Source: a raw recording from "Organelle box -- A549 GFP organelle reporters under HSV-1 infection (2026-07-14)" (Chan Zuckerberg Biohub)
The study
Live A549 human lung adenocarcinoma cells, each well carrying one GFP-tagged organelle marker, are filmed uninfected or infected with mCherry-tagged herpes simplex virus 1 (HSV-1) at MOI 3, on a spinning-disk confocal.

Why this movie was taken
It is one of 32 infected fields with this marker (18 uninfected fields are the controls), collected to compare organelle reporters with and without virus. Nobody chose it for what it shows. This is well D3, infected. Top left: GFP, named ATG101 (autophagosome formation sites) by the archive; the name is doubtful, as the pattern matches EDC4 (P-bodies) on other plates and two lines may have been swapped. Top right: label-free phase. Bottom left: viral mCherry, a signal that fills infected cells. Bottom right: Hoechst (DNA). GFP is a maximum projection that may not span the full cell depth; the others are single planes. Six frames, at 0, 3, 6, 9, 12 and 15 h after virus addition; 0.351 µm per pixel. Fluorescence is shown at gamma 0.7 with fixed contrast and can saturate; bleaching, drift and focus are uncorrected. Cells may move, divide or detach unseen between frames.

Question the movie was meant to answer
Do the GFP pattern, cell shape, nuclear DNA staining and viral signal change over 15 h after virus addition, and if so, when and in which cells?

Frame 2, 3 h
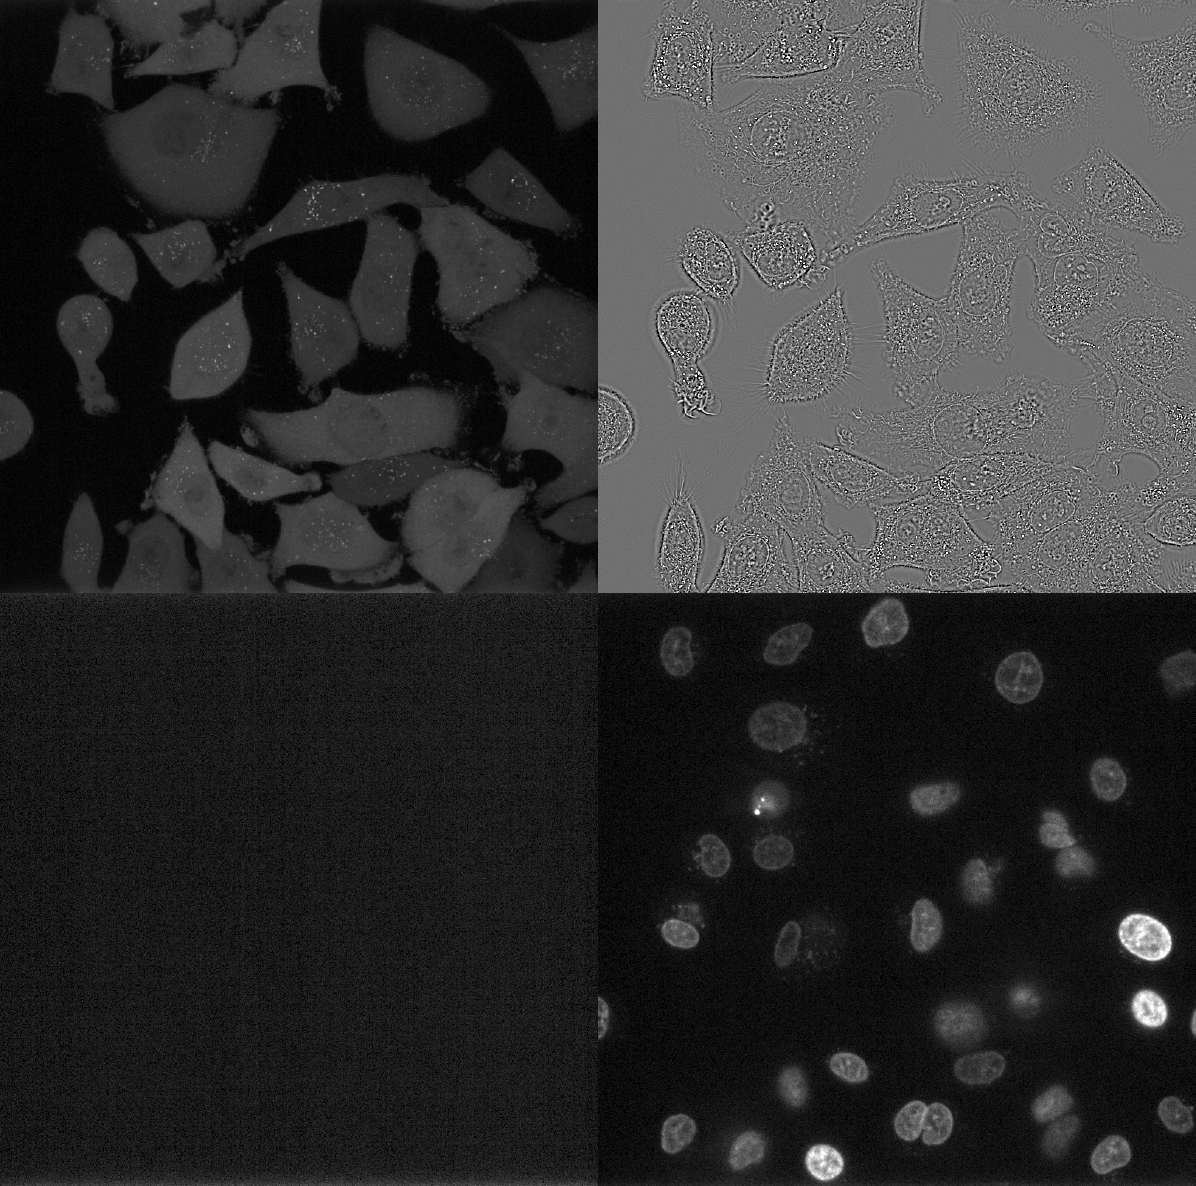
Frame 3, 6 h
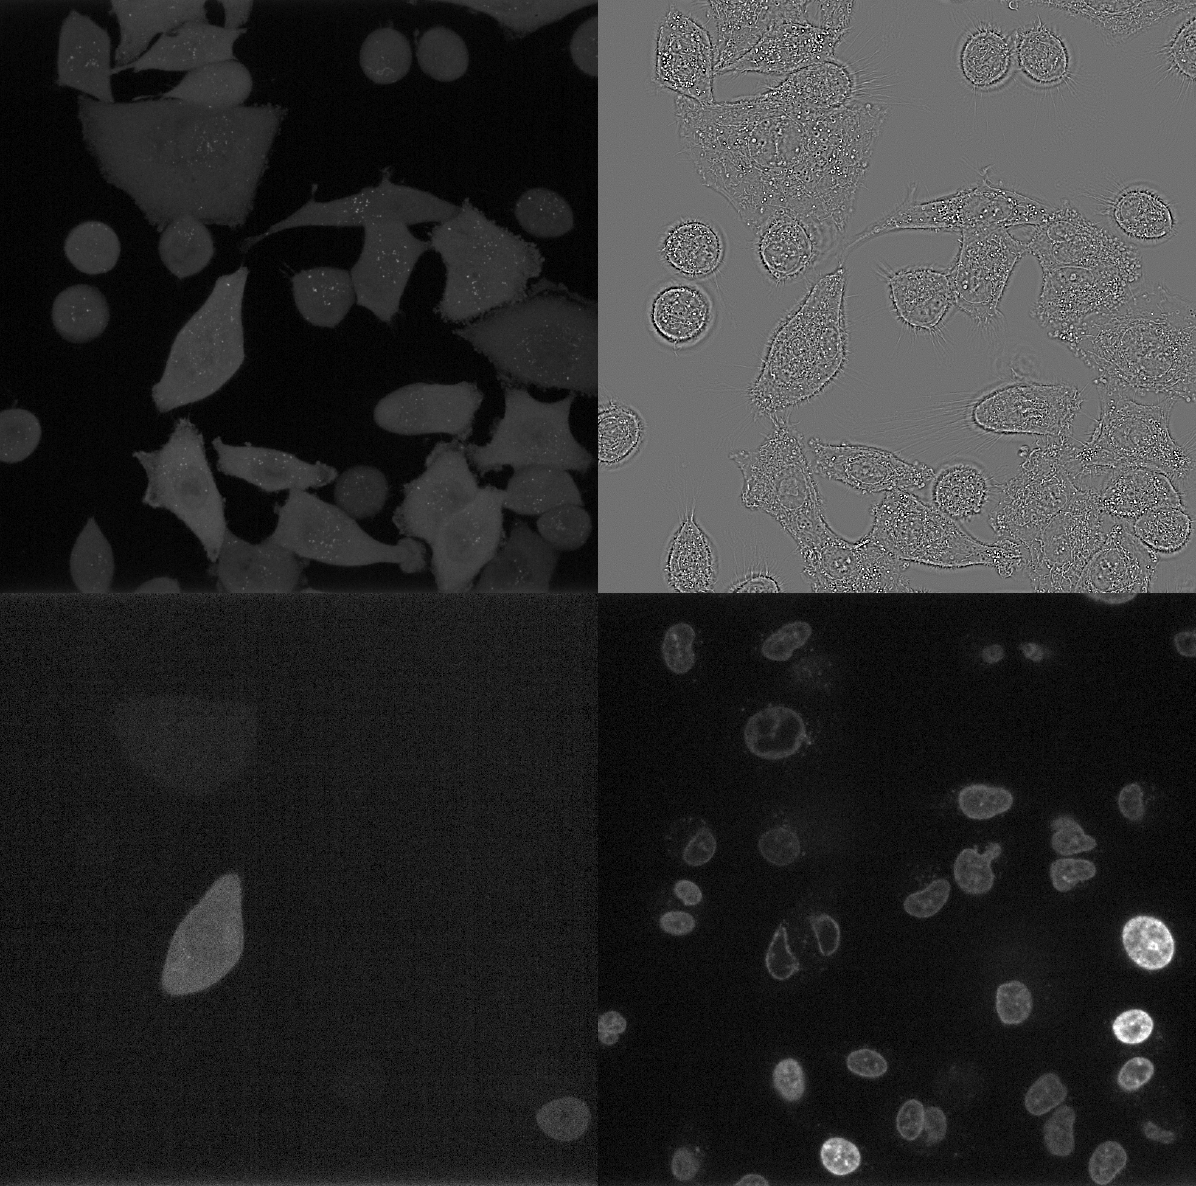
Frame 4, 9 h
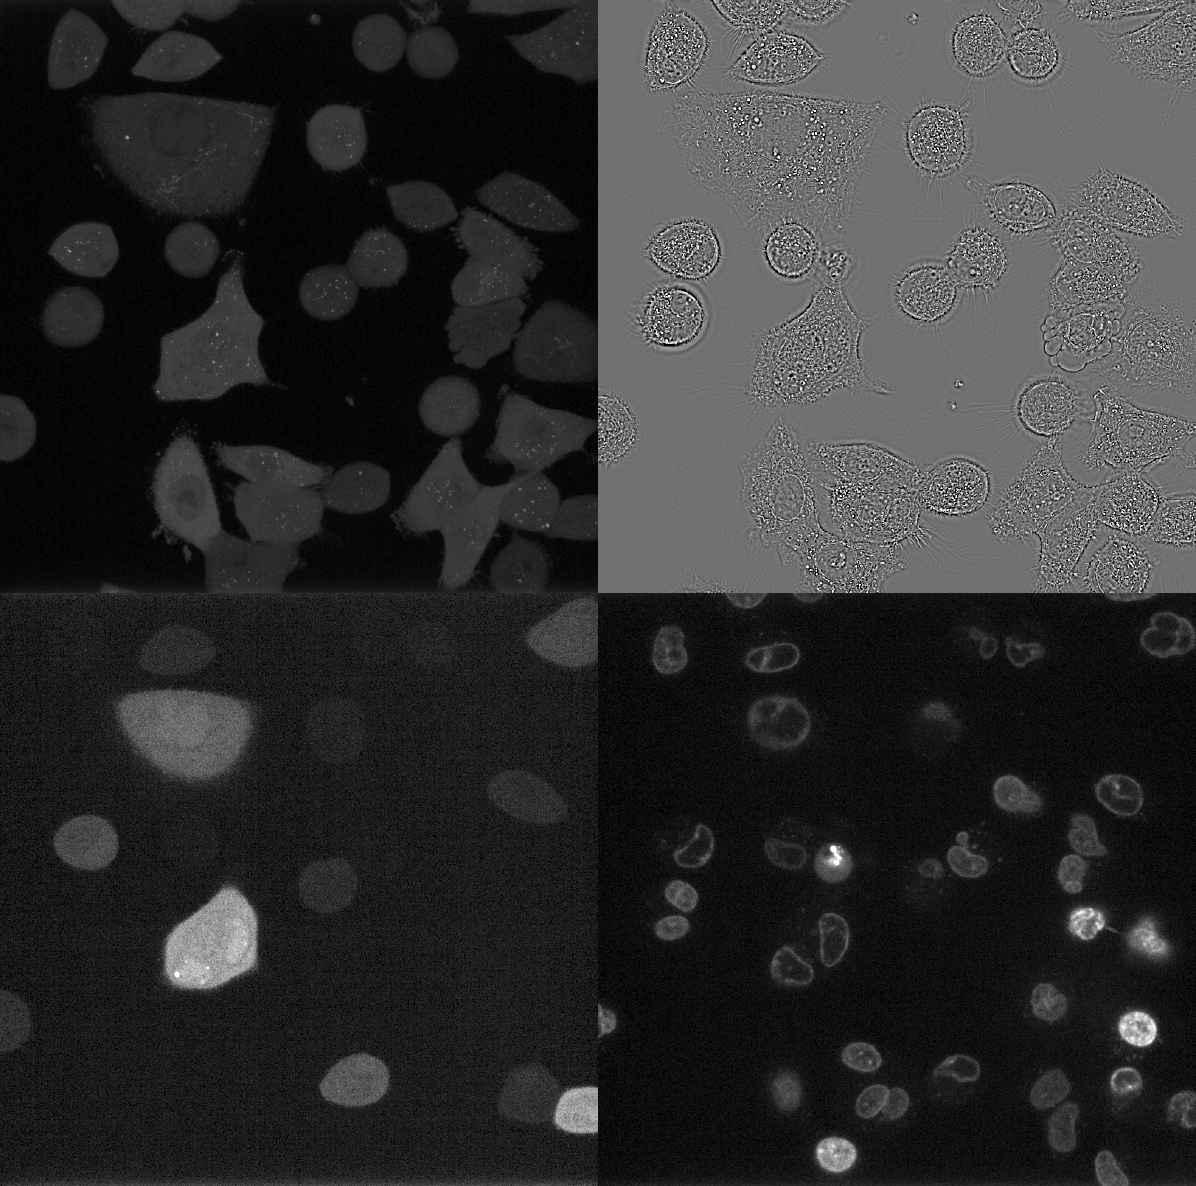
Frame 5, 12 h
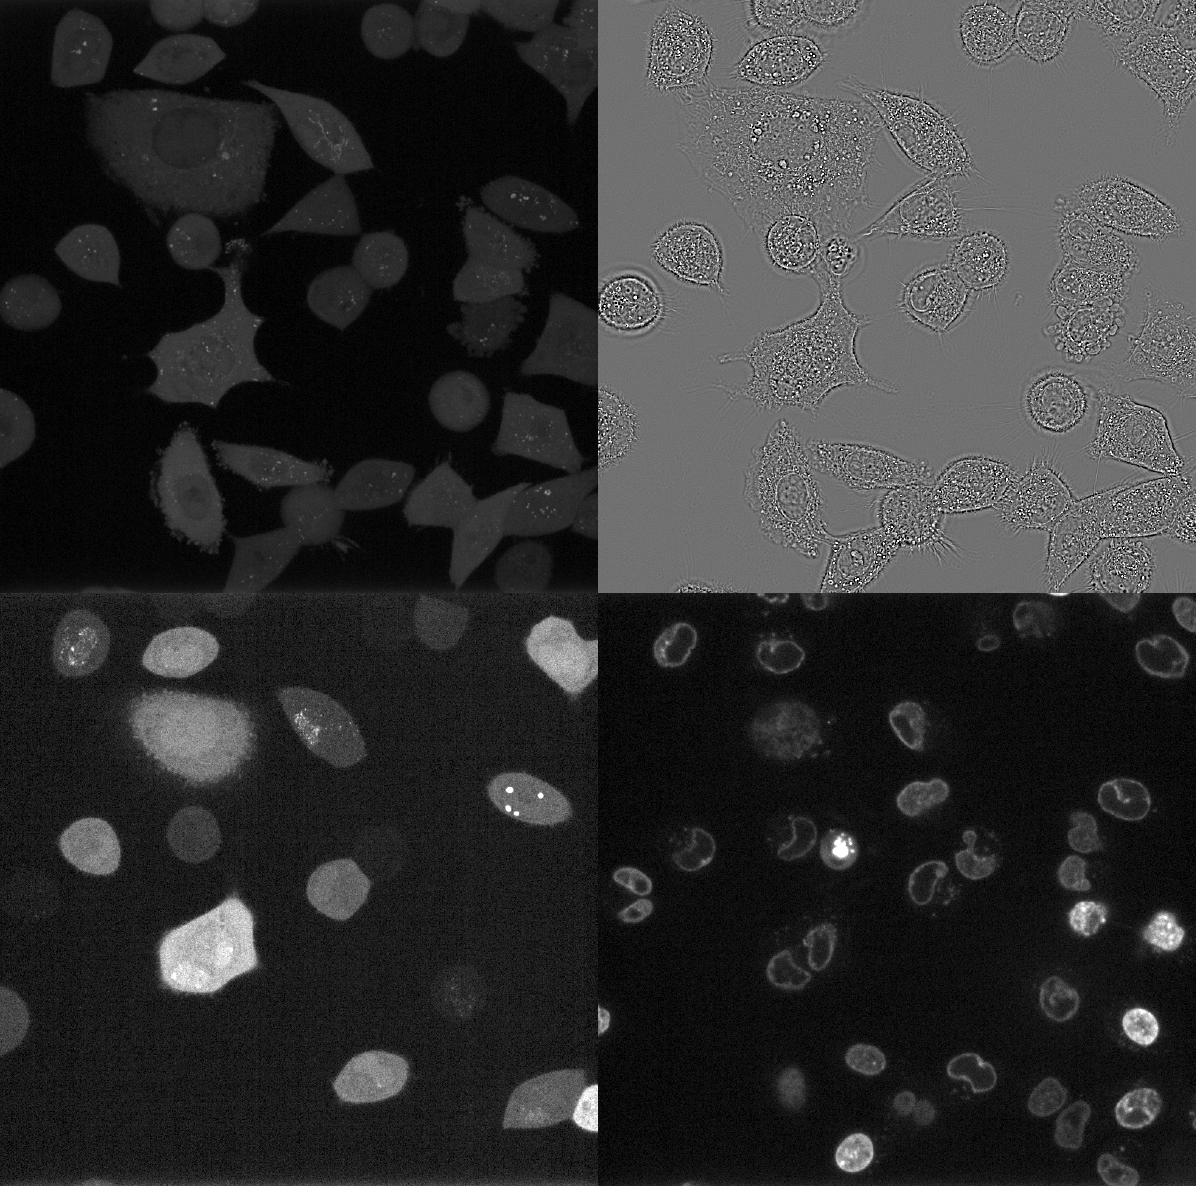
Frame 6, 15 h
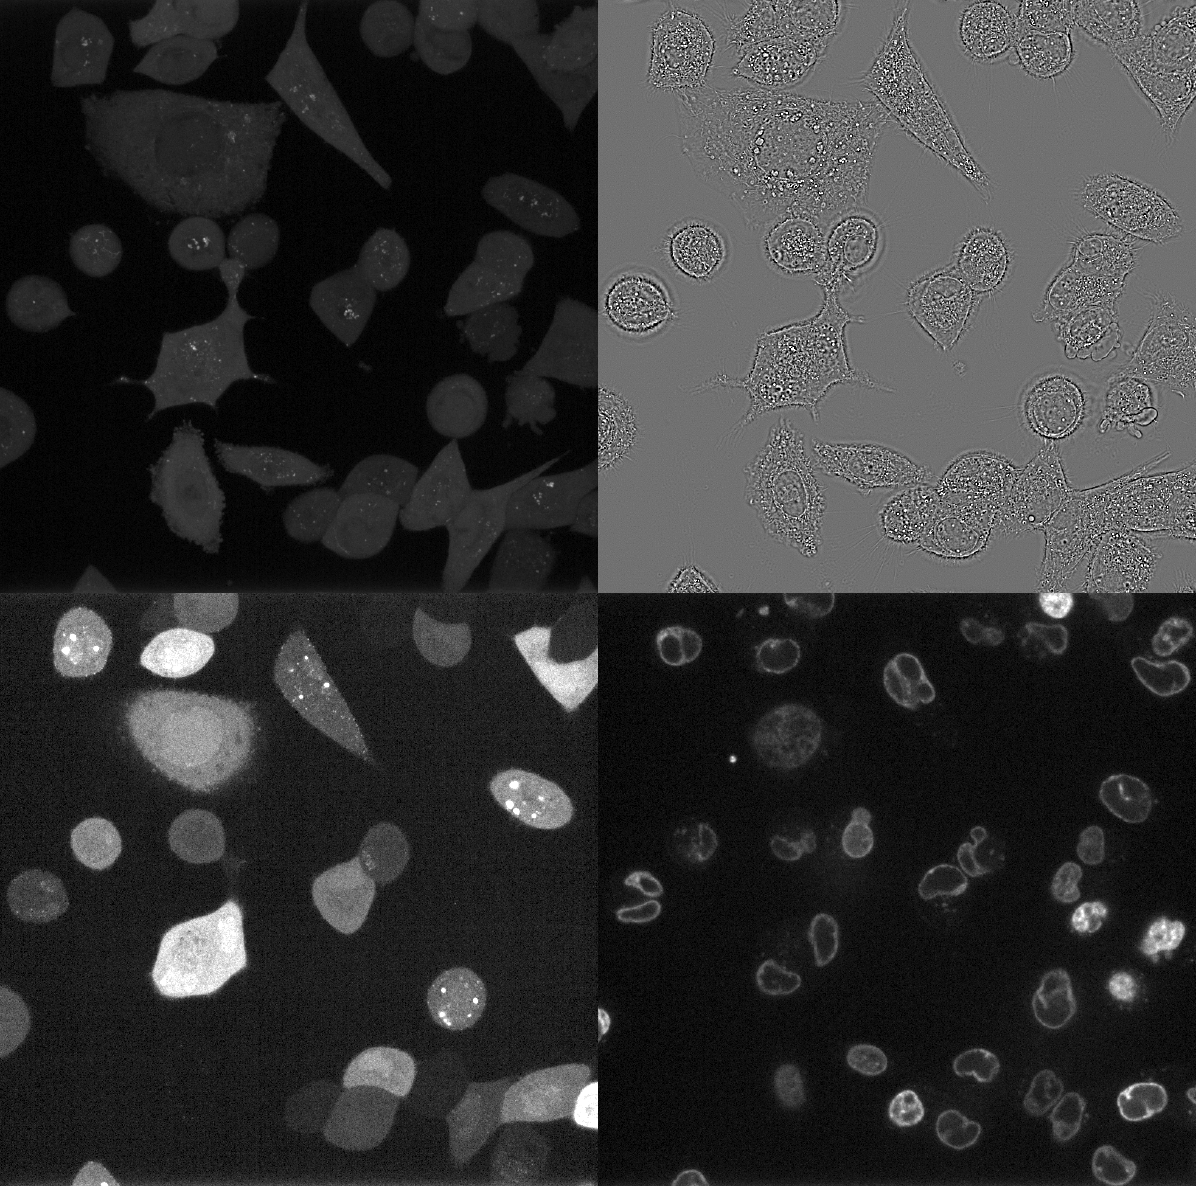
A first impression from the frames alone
Late-onset, dim cells build discrete nuclear viral bodies soon after detection, while early, bright cells mostly stay diffuse. Seen: several cells at or near background at 9 h hold nuclear specks or bodies at 12 h and large bodies at 15 h. The giant cell, positive since 6 h, and other bright cells have none. Established: a product that condenses simply with concentration should form bodies first in the brightest cells. Inference: a second factor may gate the bodies, such as the ratio of tagged protein to its partners, the stage of replication, genome number or cell state. Early and late cells could be following different infection programmes rather than one programme with a delay. Tag aggregation is the ordinary alternative.

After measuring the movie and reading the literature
Viral nuclear bodies appear in only some cells
In herpes-infected lung cells, 24 of 59 followed cells gathered the red viral signal into bright nuclear spots while others of similar brightness showed none, and across four films this was not explained by how early or how brightly the cell turned red.

The main tests went against the finding. Tag identity, other focal planes and purity of the virus stock could not be tested.

HSV-1 builds capsids in the nucleus, and fluorescent tags on capsid proteins can clump there. Here the red viral signal is either spread through the cell or also gathered in nuclear bodies. The first reader proposed that late, dim cells make bodies and early, bright cells stay even, perhaps following different programmes.

The bodies are real: all four named cells gain them between 9 and 15 h. They are nuclear, are not GFP bleed-through, and no foci appear in one uninfected control frame.

The contrast fails. The early bright two-nucleus cell has nuclear bodies at 9-12 h that vanish into near-saturating signal by 15 h. At 9 h the four-body cell was no dimmer than two neighbours that stayed even. In D3_12, two foci cells are among the first to turn red. Among 59 hand-placed cells in four movies (two wells), 24 have clear foci, 7 are intermediate and 28 lack them; onset does not separate the classes, whatever cutoff is used. Two uncorrected tests favour the reader: foci cells start dimmer in the main movie at one cutoff (p=0.031) and end dimmer in D3_12 (p=0.036). Pooled over movies, brightness at 9 h is the same (73 v 72).

What survives is narrow. Foci occur in 17/46, 24/58, 17/50 and 12/45 cell-frames from dim to bright, so brightness predicts them poorly. Real bodies pasted into focus-free cells of moderate brightness were recovered in 61/61 frames, 55/61 at 30% strength; large bodies are therefore absent from the imaged plane in most of them. But saturated late frames hid pasted bodies in 7-11 of 26 cells, faint specks were hidden in 25 of 26, and at least 4 of the 28 show specks or bodies by eye. Display saturation and the single plane thus explain part of the claimed contrast.

The best explanation is an aggregating tagged structural protein, probably capsid, varying between cells. This is inference: the record does not name the tag. VP26 fusions behave this way (PMC3432071; PMC4664988). Two sources of red signal, such as a mixed stock, is a serious rival; tagged stocks are known to revert, though to non-fluorescent virus (PMC5977239). Separate early and late programmes are not supported.

Aggregates of tagged viral protein are known; only their weak link to brightness and onset among neighbouring cells is added, at low interest. Naming the construct, cloning the stock and taking z-stacks every few minutes would decide.

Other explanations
1. Two sources of red signal: mixed stock, or free/cleaved mCherry beside a fusion. For: cells with foci and almost no diffuse signal (other4 l, other2 o), diffuse cells without large bodies, and mixed cells. Earlier VP26 fusions reverted to NON-fluorescent virus (PMC5977239), which does not itself give a diffuse variant. Untested. About 0.3; can overlap the first.
2. Separate early and late programmes (first reader). Against: onset does not separate the classes. About 0.05.
3. One programme with a fixed delay or intensity. Against: 25 of 28 focus-free cells were followed 2-3 frames (6-9 h) after onset, while 17 of 24 foci cells had foci in the onset frame; diffuse level at first foci ranged 18-970, the top value saturated. Cells may differ in pace; 3 h steps are coarse. About 0.1.
4. Hidden bodies. PARTLY TRUE. Pasted bodies were missed in 7-11 of 26 final-frame cells and pasted early specks in 25 of 26. At diffuse 40-400, pasted large bodies were recovered in 61/61 frames, 55/61 at 30%. At least 4 of the 28 'focus-free' cells show specks or bodies by eye (main E_bright, M, Q; other4 d). Other planes are untested.
5. Bleed-through, background or display: not supported.

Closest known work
Nearest: PMC3432071 (opened, passages): tagged VP26 HSV-1 forms nuclear aggregates depending on tag, position, cell type and time. Same: nuclear bodies of a fluorescent viral product. Differs: known tag; the passages read do not track foci and diffuse cells side by side. Left as new: only the weak link of bodies to brightness and onset among neighbouring live cells.
PMC4664988 (opened, passages): review; smallest puncta are capsids, large ones assemblons. Differs: no onset/brightness test in passages read.
PMC5977239 (opened, passages): VP26-mNeonGreen HSV-2; notes aggregates and reversion of earlier fusions; reports puncta, nuclear and occasional whole-cell signal. Differs: no tracking.
PMC12153267 (opened, passages): progeny production and nucleocapsid maturation begin above a late-protein threshold. Differs: sorted populations, no bodies.
PMC7948757 (opened, passages): infection stages vary between cells at one time. Differs: other reporters.
PMC5138200 (opened, passages): number of genomes starting expression per cell is limited; nuclear mCherry reporter. Differs: no bodies in passages read.
PMC2752995 (abstract only): chaperone-rich nuclear VICE domains; untested identity.

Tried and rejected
Automatic segmentation merged touching dim cells, so hand-placed discs were used. Two runs gave no output: one from a script guard (17), one probably a time-out (21). Rejected as full explanations: onset timing, 9 h brightness, fixed intensity, GFP bleed-through, background.
Adverse or unstable results: the foci count depends on cutoff (35, 31 or 24 of 59); foci cells are dimmer at first tracking in main at one cutoff (p=0.031) and at the end in D3_12 (p=0.036), both favouring the first reader; pooled onset in the other three movies leans later for foci cells (p=0.066). Many tests, no correction, small groups (3-13 per class). Weak specks in main M, N, Q fall under the cutoff. Some foci in saturated cells (other4 g; other2 p) may be bright nuclear texture, not bodies. Correlations treat repeated frames of one cell as separate.
Could the data handling produce it? mCherry is a single plane, not a projection or average; foci outside that plane are missed. Gamma display and saturation hide bodies in bright cells, which would itself create 'bright cells stay diffuse'. Only six or seven frames, 3 h apart, so the order within a step is unseen.

